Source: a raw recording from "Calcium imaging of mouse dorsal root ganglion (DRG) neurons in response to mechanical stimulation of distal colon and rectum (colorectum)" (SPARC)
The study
The authors remove mouse colorectum with its spinal nerves and dorsal root ganglia (DRGs) still attached, keep it in warm Krebs solution, and stimulate the colorectum mechanically and then chemically. The collection was made to characterise the chemosensitivity of colorectal sensory neurons and map where they lie in thoracolumbar and lumbosacral ganglia.

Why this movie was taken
It is one of many recordings, not chosen for what it shows. It films the L1 DRG of mouse 20200414 (female, 17.5 weeks, zymosan group; the record does not explain the group). VGLUT2 sensory neurons express GCaMP6f, brighter when calcium rises. Judging by the file name, the stimulus is probably graded colorectal distension (15 to 60 mmHg); onset times are not recorded. Only a small share of a ganglion's neurons serve the colon. Top: widefield fluorescence, reduced in size. Bottom: same field, aligned, showing each spot's rise over baseline relative to its surroundings (black none, white 4%), lightly smoothed. It hides field-wide changes; focus shifts, movement or debris can light it up, and rings or crescents are probably dust. 175 frames, 0 to 34.8 s, one in 12 kept, so brief events can be missed. Scale unknown.

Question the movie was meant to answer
Do any neurons in this ganglion change calcium during the recording, and if so which, when and for how long?

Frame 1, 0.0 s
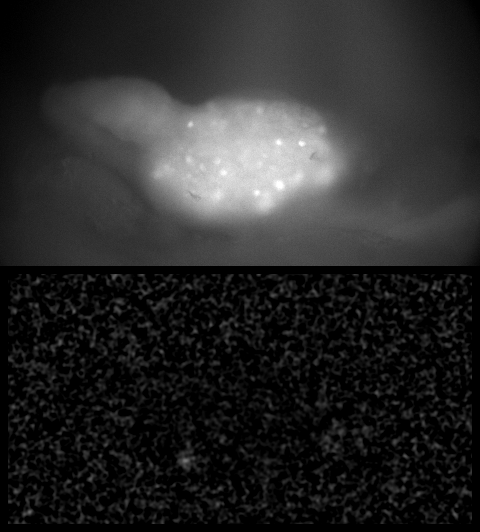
The L1 dorsal root ganglion holds the cell bodies of spinal sensory neurons. Each sends one axon branch to the periphery and another toward the spinal cord. A few of these neurons innervate the colorectum; most serve skin, muscle and other organs. In colonic afferents generally, wall stretch opens mechanosensitive channels at the endings and triggers spikes. When these invade the soma, voltage-gated calcium channels open, and GCaMP6f in the VGLUT2 neurons brightens within a fraction of a second, then fades over about a second or more as calcium is cleared. Graded distension, the probable stimulus, would test which somata are recruited and whether they fire briefly or throughout.

At the start the ganglion appears at rest. Its glow is probably summed GCaMP6f from many somata, blurred by out-of-focus light and tissue autofluorescence, with a nerve or root continuing from one end. About ten compact somata stand out, but steady brightness may mean high expression, elevated resting calcium or poor health rather than firing. None of them shows a clear rise over baseline. The one faint patch in the change map lies beside a dark fleck on the ganglion's surface, so slight movement explains it at least as well as a neuron's activity.

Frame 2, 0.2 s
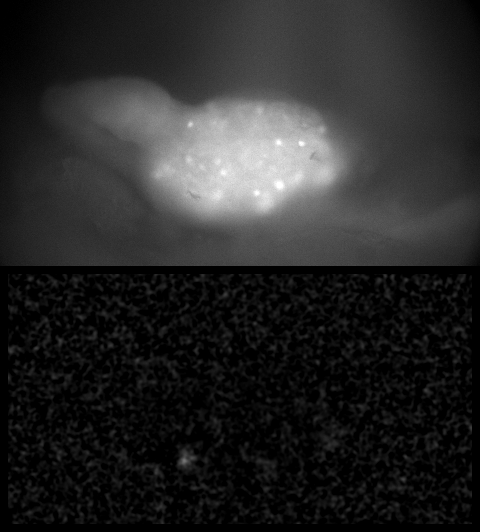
One spot near the ganglion's lower edge stays above its baseline, while the bright somata still show no clear rise. The spot keeps its place beside the dark fleck and stands out a little better, partly because the surrounding noise has dropped, so I would not call this a new calcium increase.

Its persistence and rounded shape make a neuron somewhat more plausible than my first note allowed. If it is one, calcium was already raised when filming began, so its onset was missed and cannot be tied to distension. The patch is broader than the sharp somata and matches no distinct bright cell, which would fit a soma lying deeper, blurred by overlying tissue. A small shift of the fleck could still produce it. A smooth fade over the next second or so would favour calcium clearance after earlier spikes; a lasting glow would fit sustained firing, but also a displaced fleck or changed focus.

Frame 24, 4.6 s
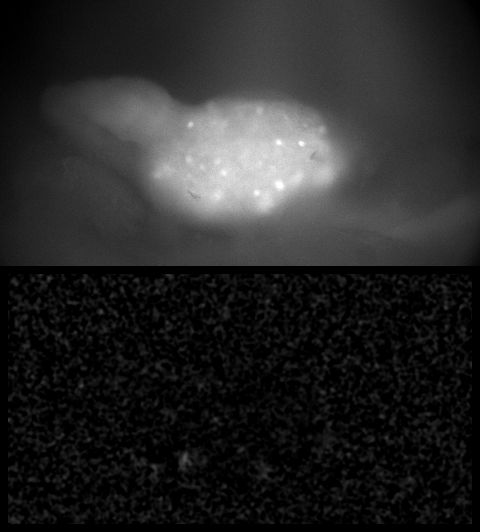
No neuron begins a clear calcium response over these four seconds, and the sharp, bright somata remain near their resting level. The patch beside the fleck is still present but swings about threefold, dropping from 0.6 to 1.2 s, recovering to its brightest at about 4.2 s and sinking again by 4.6 s. It does not show the smooth fade I proposed as a test, so calcium clearing after one earlier burst is now unlikely, since GCaMP6f would normally have dimmed by now.

Repeated bursts in a deeper soma remain possible, but moving tissue is at least as likely. Faint, broad haze also comes and goes over blurred bright areas along the ganglion's opposite margin, which hints at a shared optical cause, and the sharp somata themselves keep their places. A weak point near one dim soma barely exceeds the noise, so I would not count it as a response. If distension has started, it has not visibly recruited cells here; it may equally not have begun.

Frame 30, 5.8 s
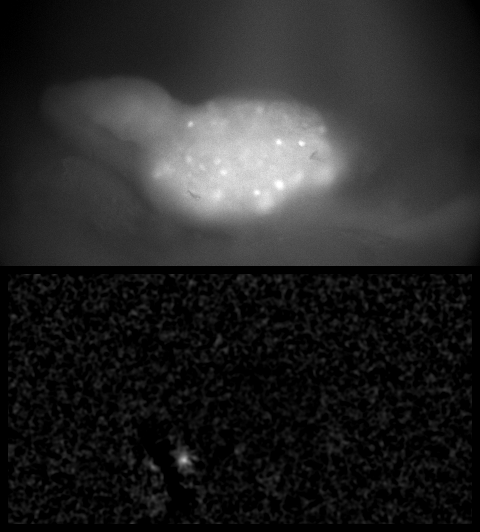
The ganglion most likely moved slightly here, though one neuron may have begun to respond. The patch beside the fleck faded into the noise by about 5.2 s, then returned at 5.6 s and by 5.8 s was brighter than at any earlier point. That loss corrects my earlier suggestion of steady firing or chronically high calcium, since neither predicts a complete gap.

A spike burst raising calcium in one soma would fit the compact spot and its rise within about 0.4 s. However, an elongated band of reduced signal appeared with it, running along the nearby margin of the ganglion and beyond. One active soma would not dim a strip like that, whereas a margin shifting or tilting would, and the same shift could uncover tissue beside the fleck. Distension might tug the ganglion through its attached nerve, but that is a guess. The sharp somata still show no rise. If spot and band disappear together, movement is favoured; a spot outlasting the band would favour a neuron.

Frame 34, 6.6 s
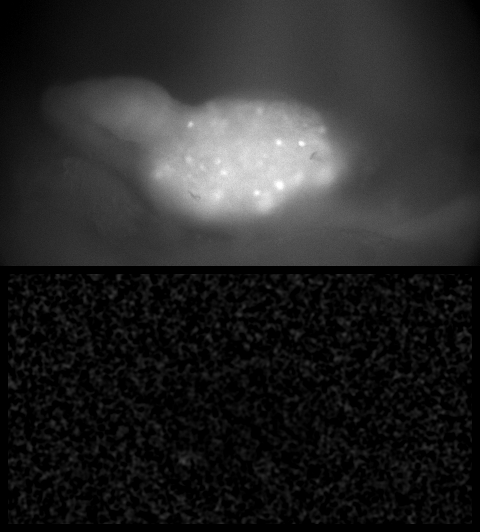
The ganglion or the tissue beside it most likely settled back after a brief displacement, and no neuron shows a convincing calcium transient. The patch beside the fleck and the dimmed band along the margin were both near their strongest at about 6.0 s. They weakened together at 6.2 s and had collapsed by 6.4 s. That shared ending meets the test I set for movement. A faint strip of raised signal on the band's far side also came and went with it, as expected when an edge slides and slips back.

The patch lost most of its signal within about 0.2 s. Sensory somata usually clear calcium more slowly, leaving a GCaMP6f tail, so this abrupt drop also argues against a spike burst. A weak trace remains at the spot, barely above noise, so a small response in a deeper soma is not excluded. The sharp somata stay at rest. What tugged the tissue is unknown; a colonic or bath disturbance is possible.

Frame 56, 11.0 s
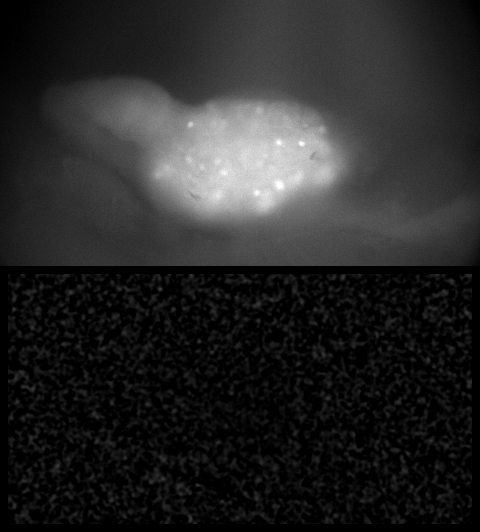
The ganglion's neurons stay quiet for these four seconds, and none of the visible somata shows a calcium rise that stands clear of the noise. The patch beside the fleck flares once more, reaching roughly 60% of its earlier peak at about 7.0 s, falls away by 7.4 s and leaves only brief traces until 9 s. By 9.6 s weak haze lies on its marginal side instead and lingers toward 10.8 s. The somata keep their positions through all of this, so something local beside the ganglion's edge, perhaps a strand or film of tissue lying over it, probably sways rather than the whole ganglion. A deeper soma firing there is hard to reconcile with a signal that changes sides. A faint point near the lower somata at about 7.4 s did not last, so I do not count it.

The bright somata hold their brightness, which suggests strong expression or high resting calcium rather than new spiking; the brightest is at the top of the recorded range, so its centre could not show a rise. If distension is under way, any colonic afferents here are below threshold, too deep to resolve, or firing too little to lift GCaMP6f above the background. It may equally not have started, so this silence does not show that L1 lacks colonic neurons.

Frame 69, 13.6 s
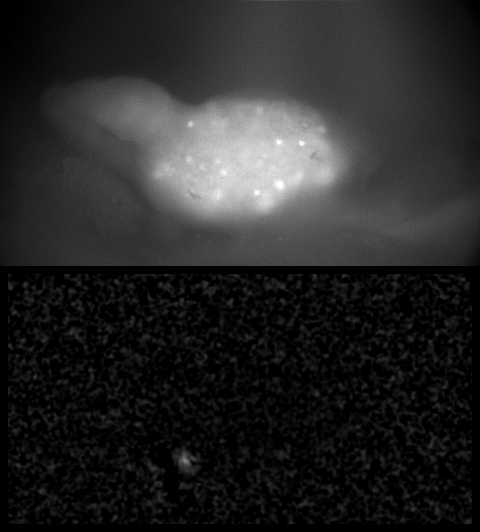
Something beside the ganglion's edge sways again, while one bright soma may show a very small calcium rise. The patch beside the fleck reappears by 11.2 to 11.4 s and is almost lost by 11.8 s. Broader haze then appears to one side of it at 12.8 s, and the patch is back, stronger, at 13.6 s. A calcium signal should stay on its own soma. This one changes sides, and a dimmed strip again borders it toward the margin. The ganglion itself steps sideways by only about a twentieth of a soma's width, at about 12.6 s, after the patch had already come and gone, so the two movements are largely separate.

The brightest lower soma deserves more attention. A faint rise at its border begins at about 11.2 s, is strongest at 12 to 12.8 s, including moments when the fleck patch is absent, and is still weakly present at 13.6 s. That duration could fit a few spikes followed by calcium clearance. It is under 1%, though, and the soma's centre is too bright to record an increase. A small dim soma elsewhere also rises by about half a percent at 12 to 13.4 s, which is too weak to call a response. Stronger, cell-shaped recurrences would support either one.

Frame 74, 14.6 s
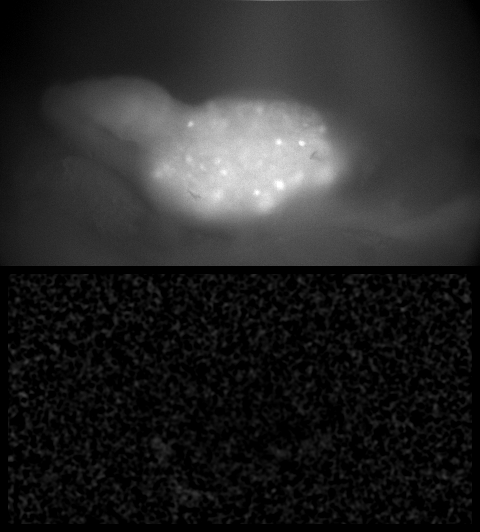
The swaying beside the ganglion reverses phase, while the ganglion itself stays where it was and its brightest lower soma keeps a very weak signal that could be calcium. The patch beside the fleck fades stepwise from 13.6 s and is lost by 14.4 to 14.6 s. Taken alone, this slower decline would suit GCaMP6f dimming as a soma clears calcium. However, the dimmed strip beside it disappears early in the same decline, and by 14.6 s faint haze lies on the marginal side, near where the strip had been. The sharp somata do not change position across this reversal, so overlying or adjoining tissue sliding past the edge explains it better than one neuron's activity or a slide of the whole ganglion.

The brightest lower soma still shows a faint glow at its border, including at 14.4 s when the fleck patch is nearly absent. A few spikes could sustain this, but it neither grows nor takes a clear cell shape, and faint haze also appears nearby at 14.6 s. Slight misalignment of a very bright cell remains at least as likely. The other sharp somata stay at rest.

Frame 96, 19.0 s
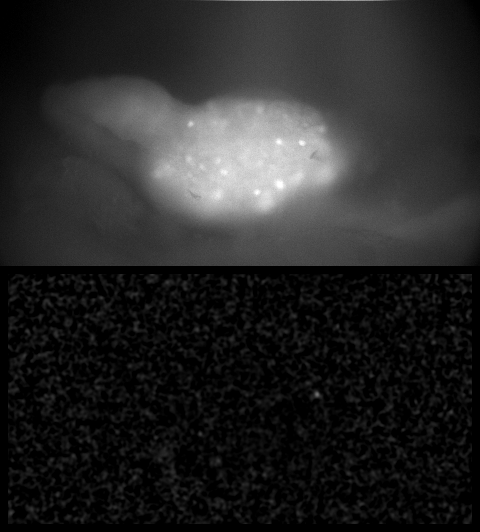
One neuron near the ganglion's margin appears to be starting a calcium response, the best candidate so far. A compact, soma-sized point emerges at 18.4 s among small dim somata at the end away from the attached nerve or root, and rises to about 2% by 19.0 s; it was not evident at 18.2 s. It has no dimmed strip beside it, unlike the fleck patch. The ganglion does step sideways by about a tenth of a soma's width at 19.0 s, but the point was already present while the somata were at rest, so that step did not create it. A spike burst opening calcium channels in one soma would fit, although drifting debris could look similar. A point that stays put and fades over a second or more would support GCaMP6f reporting spikes.

A second, small dim soma in the other half also lifts slightly above baseline from about 17.6 s, by roughly 1%. This is too weak to count as a response yet.

The fleck patch strengthens at 16.0 to 16.8 s, vanishes by 17.4 s, returns at 18.2 s and fades again, without matching shifts of the somata. Local swaying tissue still fits best, though rhythmic firing is not excluded. The brightest lower soma has lost its faint glow, leaving its possible response unsupported.

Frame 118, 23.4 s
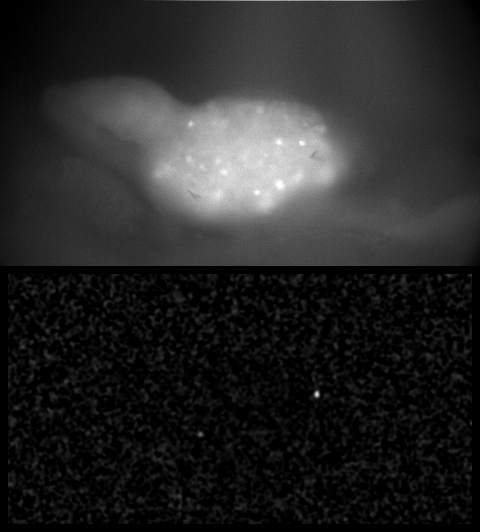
One neuron near the ganglion's margin now shows a sustained calcium rise, the first convincing response in this movie. The soma-sized point has stayed in place and strengthened to about 4% above baseline by 21.2 s; it eases slightly near 22.8 s and is strong again at 23.4 s. I had expected fading, but continued growth fits repeated spiking that delivers calcium faster than the cell clears it. Individual spikes are not resolved.

Tissue movement explains this poorly. The ganglion keeps the same small offset from 19.0 to 23.4 s while the signal climbs, and beside the fleck the patch at 21.2 s gives way to haze that vanishes by 23.4 s, while the point holds. Debris stuck on the surface is less likely but possible. In colonic afferents generally, some endings discharge throughout maintained stretch (PMC3791392), so a distension step could drive this cell; without onset times, spontaneous firing fits too.

The small dim soma in the ganglion's other half keeps a signal of under 1% until about 21 s, loses most of it by 22 s, then rises again from about 22.8 s to a distinct, weaker point at 23.4 s. That point needs to persist before I count it as recruitment.

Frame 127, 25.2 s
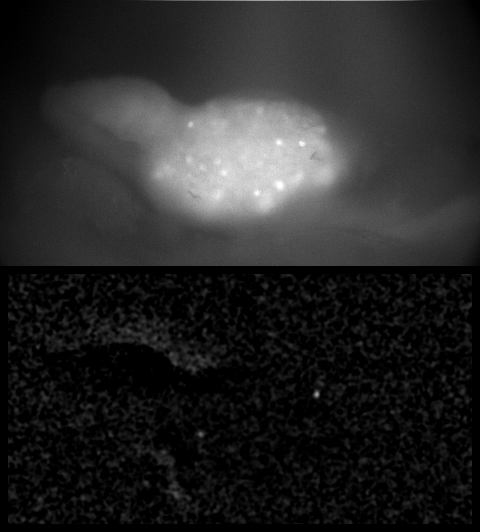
The marginal neuron holds its raised calcium, and a second neuron in the other half of the ganglion probably has a small response of its own. At 23.8 s the ganglion steps back by nearly a tenth of a soma's width and both signals stay unchanged, so neither is produced by the ganglion's position. The marginal soma's signal is slightly weaker by 25.2 s, nearly seven seconds after it appeared. Continued spiking at a slowing rate would fit, as adapting afferents do during maintained stretch, but a slight focus change could also dim it.

The second point remains on the same small dim soma at about 2%, sinking close to noise at 24.4 to 24.6 s and returning by 24.8 s. A few irregular spikes could produce this. Its weakness keeps it provisional.

At 25.2 s the attached nerve or root abruptly dims by about 2%, leaving a raised strip outside its edge. The somata have not moved yet, so this looks like the start of a tilt, a depth change or a passing shadow. A dimming that fills the whole nerve is not evidence of axonal calcium, and a tug from the colon is only a guess.

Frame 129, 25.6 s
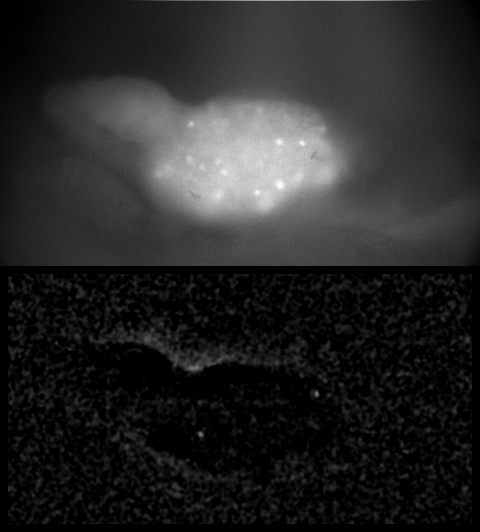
The whole ganglion moves here, likely partly in depth, while both candidate neurons keep their calcium signals. The dimming that began along the attached nerve or root spreads over the ganglion within about 0.4 s, reaching 2 to 3% at 25.6 s, and the somata jump sideways by roughly a tenth of a cell's width at 25.4 s. Signal rises outside the near margin, and more faintly outside the opposite margin too. A pure sideways slide should give opposite signs on opposite sides, so a change in depth or tilt, or a shadow crossing the ganglion, must be part of it. So uniform a drop is not what calcium in individual neurons would do. Whether the colon pulled on the tissue is unknown.

The second neuron's point stays on its small dim soma and looks slightly stronger, which supports a real response. That gain may not be new spiking, because its surroundings dimmed. The marginal neuron's signal weakens and becomes uneven; calcium could be falling as firing slows, but movement of the soma could do the same. No further neuron is clearly recruited.

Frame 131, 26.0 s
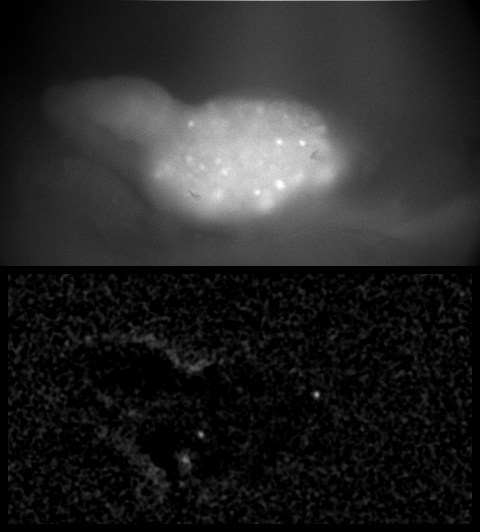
The ganglion's dimming is passing, but its somata stay displaced, and both candidate neurons keep raised calcium. The raised strip along the margin thins at 25.8 s and is weaker still by 26.0 s, though part remains where the nerve or root joins. The sharp somata are still offset by roughly a tenth of a cell's width, so the tissue has not sprung back; the depth change or shadow is easing over a ganglion that settled in a new place. The patch beside the fleck reappears at 25.8 s with dimmed tissue next to it, as before, so I read it as local swaying rather than a third neuron firing.

The marginal neuron's signal, uneven at 25.6 s, is compact and brighter again by 26.0 s. Its dip is therefore better explained by the soma moving or defocusing than by the slowing of firing I suggested, although a fresh spike burst could also restore it. The second neuron gains slightly on its small dim soma even as its surroundings recover, which strengthens the case for a modest, sustained calcium rise. Whether distension drives either cell remains unknown.

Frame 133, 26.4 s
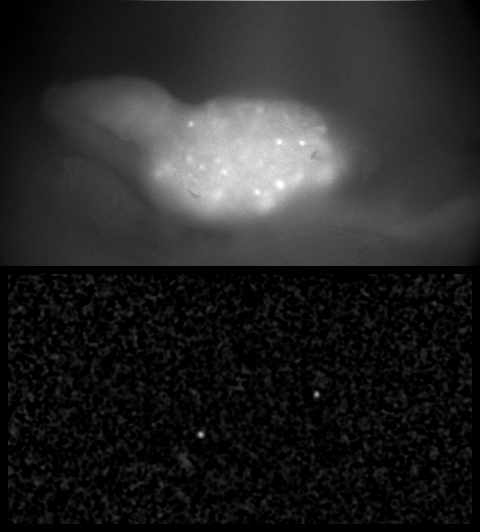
The disturbance passes without the ganglion returning to its earlier position, and two neurons still hold raised calcium. The overall dimming and the strip along the nerve or root are nearly gone by 26.2 s, while the somata remain offset by about a tenth of their width. The patch beside the fleck lasts slightly longer, then fades to a faint trace by 26.4 s together with its dimmed border, as local swaying would predict rather than a third neuron clearing calcium.

The second neuron stays compact on its small dim soma and climbs to about 3% by 26.4 s. At 25.6 s I warned that dimmed surroundings might inflate its signal, but it has grown as they recovered, so a real, sustained rise is now well supported. Continued spiking probably maintains it, since a single burst at 23.4 s should largely have faded by now. The marginal neuron also persists at a lower level than at 23 to 24 s. The other bright somata show no rise, so visible activity remains confined to these two cells.

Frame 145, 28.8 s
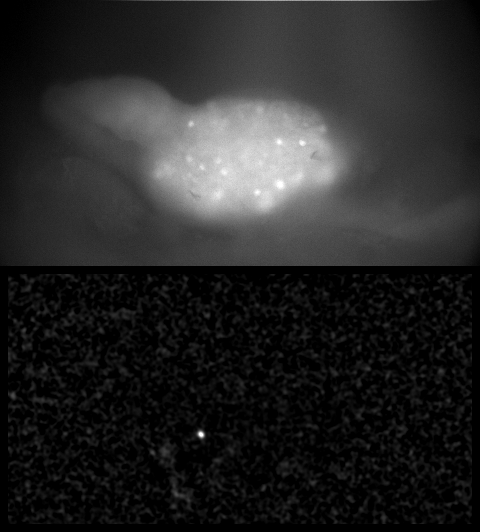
The two neurons part ways: the marginal neuron ends its response while the second one's calcium keeps climbing. The marginal soma holds a reduced signal of about 2 to 2.5% until 28.2 s, then loses it within about 0.6 s and is at baseline by 28.8 s, giving a response of roughly 10 s. A held level followed by a quick fall suits firing that continues at a lower rate and then stops, leaving GCaMP6f to dim as calcium is cleared. The somata do not change position during the fall, so movement does not explain it.

The second neuron doubles its signal on its small dim soma, from about 3% at 26.4 s to 6% at 27.6 s, dips slightly at 28.0 s and then resumes. Its firing has probably quickened, so calcium enters faster than it is removed. Haze beside the fleck flares at 26.8 s, disappears by 28.0 s and returns, but this soma stays bright throughout, so swaying tissue does not explain it. A tilt could favour one soma over the other, though the remaining bright cells show no matching change. Different thresholds or adaptation to distension could separate the two cells; independent spontaneous firing could too.

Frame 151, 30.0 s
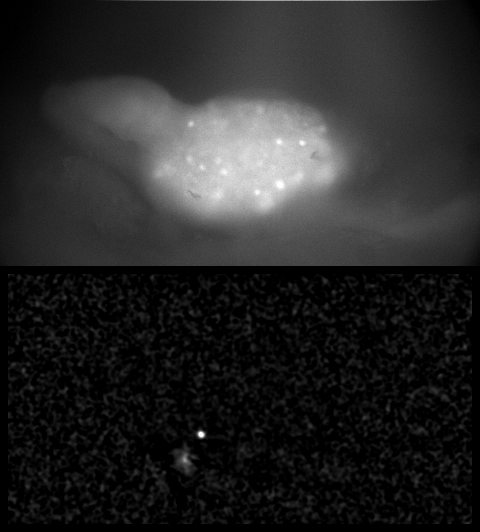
The second neuron's calcium is still climbing, while the marginal neuron stays silent. The signal on the small dim soma does not move, and its fluorescence grows from about 5.4% to between 6 and 7% above baseline between 28.8 and 30.0 s, more than six seconds after it became distinct. The change map is close to its ceiling here and makes this look like a plateau, but the cell itself is still brightening. A GCaMP6f signal from one burst should have declined visibly by now, so repeated spiking probably keeps calcium entry ahead of clearance.

The tissue beside the fleck moves separately: its haze is nearly gone by 29.2 s, then flares at 30.0 s as a ragged patch with a dimmed border. That fits renewed swaying rather than recruitment of a third neuron, and the soma's steady course through both phases strengthens its case as a real response. Sustained firing would suit a slowly adapting afferent under maintained stretch, but without onset times ongoing spontaneous activity fits equally well.

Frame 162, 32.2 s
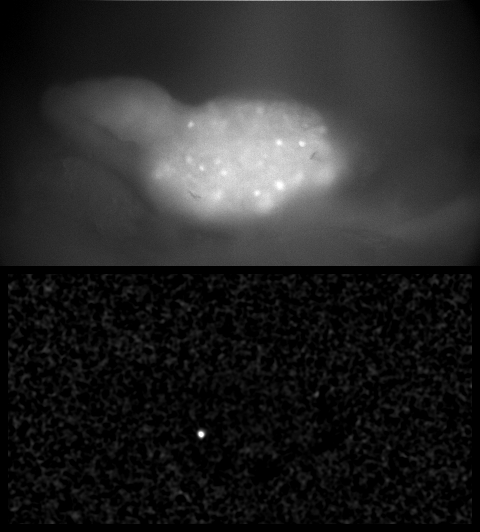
The second neuron reaches its highest calcium, and the marginal neuron stirs weakly again. The small dim soma climbs to about 8% above baseline by 30.4 to 30.6 s, roughly eight seconds after its steady rise began, and then levels off near 7 to 8% through 32.2 s. Repeated firing probably now just balances calcium clearance. A soma that has lost control of its calcium could also hold a plateau, and only a later decline would make that less likely.

The ganglion steps back by about a tenth of a soma's width at 30.4 s without disturbing this signal. Tissue beside the fleck sways independently: its patch nearly vanishes at 30.4 to 30.6 s, returns by 30.8 to 31.4 s with a dimmed border, and is gone by about 32.2 s. Movement does not sustain the soma's signal.

A faint point returns at 31.2 s exactly where the marginal neuron fell silent and stays through 32.2 s at about 1%, roughly a quarter to a third of its earlier strength. Holding one place for a second makes noise unlikely, so a few renewed spikes are plausible. It began after the ganglion's step back at 30.4 s, so a slight focus change is not fully excluded.

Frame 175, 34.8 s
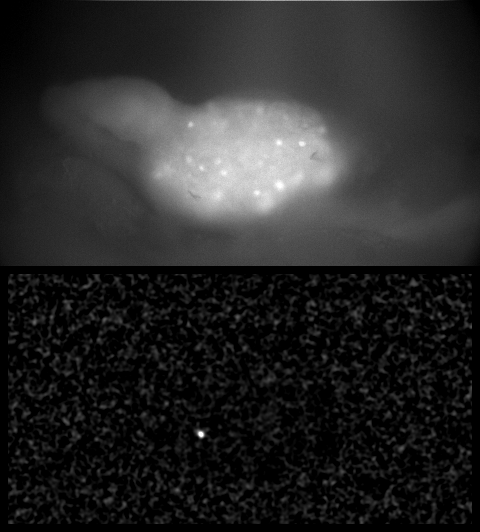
The second neuron briefly loses part of its calcium signal and regains it, and it is still raised when the recording ends, about 12 s after its steady rise began. Its signal falls from 7 to 8% above baseline to about 5% at 33.4 to 33.8 s and is back near 8% by 34.4 s. The ganglion does not move during this dip, so a pause or slowing of spikes followed by renewed firing is the likeliest cause. A cell that can shed a third of its signal and rebuild it within about a second is clearing calcium, which makes failing calcium control unlikely. The full decline is not captured.

The faint signal at the marginal neuron's position lasts until about 33.4 s and is gone by 33.8 s, a weak second episode of about two seconds. Tissue beside the fleck shows only weak haze at 33.0 s.

Two neurons therefore give credible responses: the marginal one from about 18.4 to 28.8 s, with a possible weak return at 31.2 to 33.4 s, and this one from about 22.8 s to the end. Their staggered timing could reflect different thresholds and adaptation to distension, or independent spontaneous firing. Stimulus timing would be needed to decide, and neither is shown to innervate the colon.

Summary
L1 sensory neurons carry signals from peripheral endings toward the spinal cord. Spikes invading the soma open calcium channels, so GCaMP6f reports firing indirectly, as the balance between calcium entry and clearance.

For the first 18 s no neuron gave a convincing response. A patch beside a surface fleck flared and collapsed with a dimmed border (for example 5.6 to 6.4 s) in a pattern that ran off the ganglion and did not follow the somata, so it is most likely swaying tissue or another optical disturbance. At 18.4 s a soma-sized signal appeared near the margin, reached about 4% by 21 s, eased after 24 s, and fell to baseline between 28.2 and 28.8 s. A second, small dim soma in the other half rose by about 1% from 17.6 s, sank by 22 s, then climbed from about 22.8 s to 8% at 30.5 s; it dipped to 5% near 33.5 s and recovered. The ganglion shifted by about a tenth of a soma's width at 19.0, 23.8, 25.4 and 30.4 s and dimmed by 2 to 3% at 25.6 s, but both signals ran on through the shifts that fell within them. Repeated firing probably sustained them, although neither individual spikes nor the stimulus could be seen.

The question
Yes: two neurons probably change calcium, and the movie answers the question partly. The second neuron is the stronger case. It is absent at 6.6 s, weak at 23.4 s, about 3% at 26.4 s and bright at 34.8 s, and its soma also stands out better in the raw fluorescence. Its main response lasts at least 12 s, and its end is not captured. The marginal neuron responds from about 18.4 to 28.8 s, roughly 10 s, and may return weakly at 31.2 to 33.4 s. It matches no distinct bright soma, but other recordings of this ganglion show a compact signal that comes and goes at the same place, which makes debris less likely. Small, brief, deep or field-wide responses could be missed. Whether distension caused either response, and whether either cell serves the colon, remains unanswered. Both positions are also active in recordings of this ganglion labelled mucosal shear or distension at another layer, so ongoing firing or sensitivity to more than one stimulus is possible.

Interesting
1. The two neurons overlap for about 6 s, then one falls silent while the other climbs. This could reflect different thresholds or adaptation. In published lumbosacral recordings with a similar preparation, pressure was stepped through 15, 30, 45 and 60 mmHg for 5 s each, and high-threshold cells joined only at the noxious steps (PMC6513768); whether this L1 recording used the same timing is unknown. I am fairly sure of the timing but unsure of the cause. Repeated distensions with recorded pressure, plus retrograde labelling from the colon, would test it.

2. The second neuron's calcium builds over about 8 s, levels off, then dips by a third and recovers within about a second. Changing spike rate is the likeliest cause. In the mucosal shear recording labelled as the same layer, the same soma starts high and returns to baseline over about 20 s, so its calcium is not permanently stuck, though release from internal stores could contribute. In the published work single spikes were resolved up to about 4 Hz and merged at 8 Hz (PMC6513768), so a smooth climb fits either fast firing or the sparse sampling here. I am fairly confident of the time course. Simultaneous axon recording, blocking spikes with lidocaine on the nerve and filming recovery would separate these.

3. The bright somata show no clear response, whereas a dim one does. Four of the bright ones stay within about 1% of their resting level. The brightest is clipped at its centre, so its silence cannot be judged; its border rose by under 1% at 11 to 14 s. High resting signal may reflect strong expression, high calcium or poor health. I am confident of the contrast for the unclipped cells in this movie only. A later high-potassium challenge at lower exposure and a viability dye would show whether the bright cells can still respond.

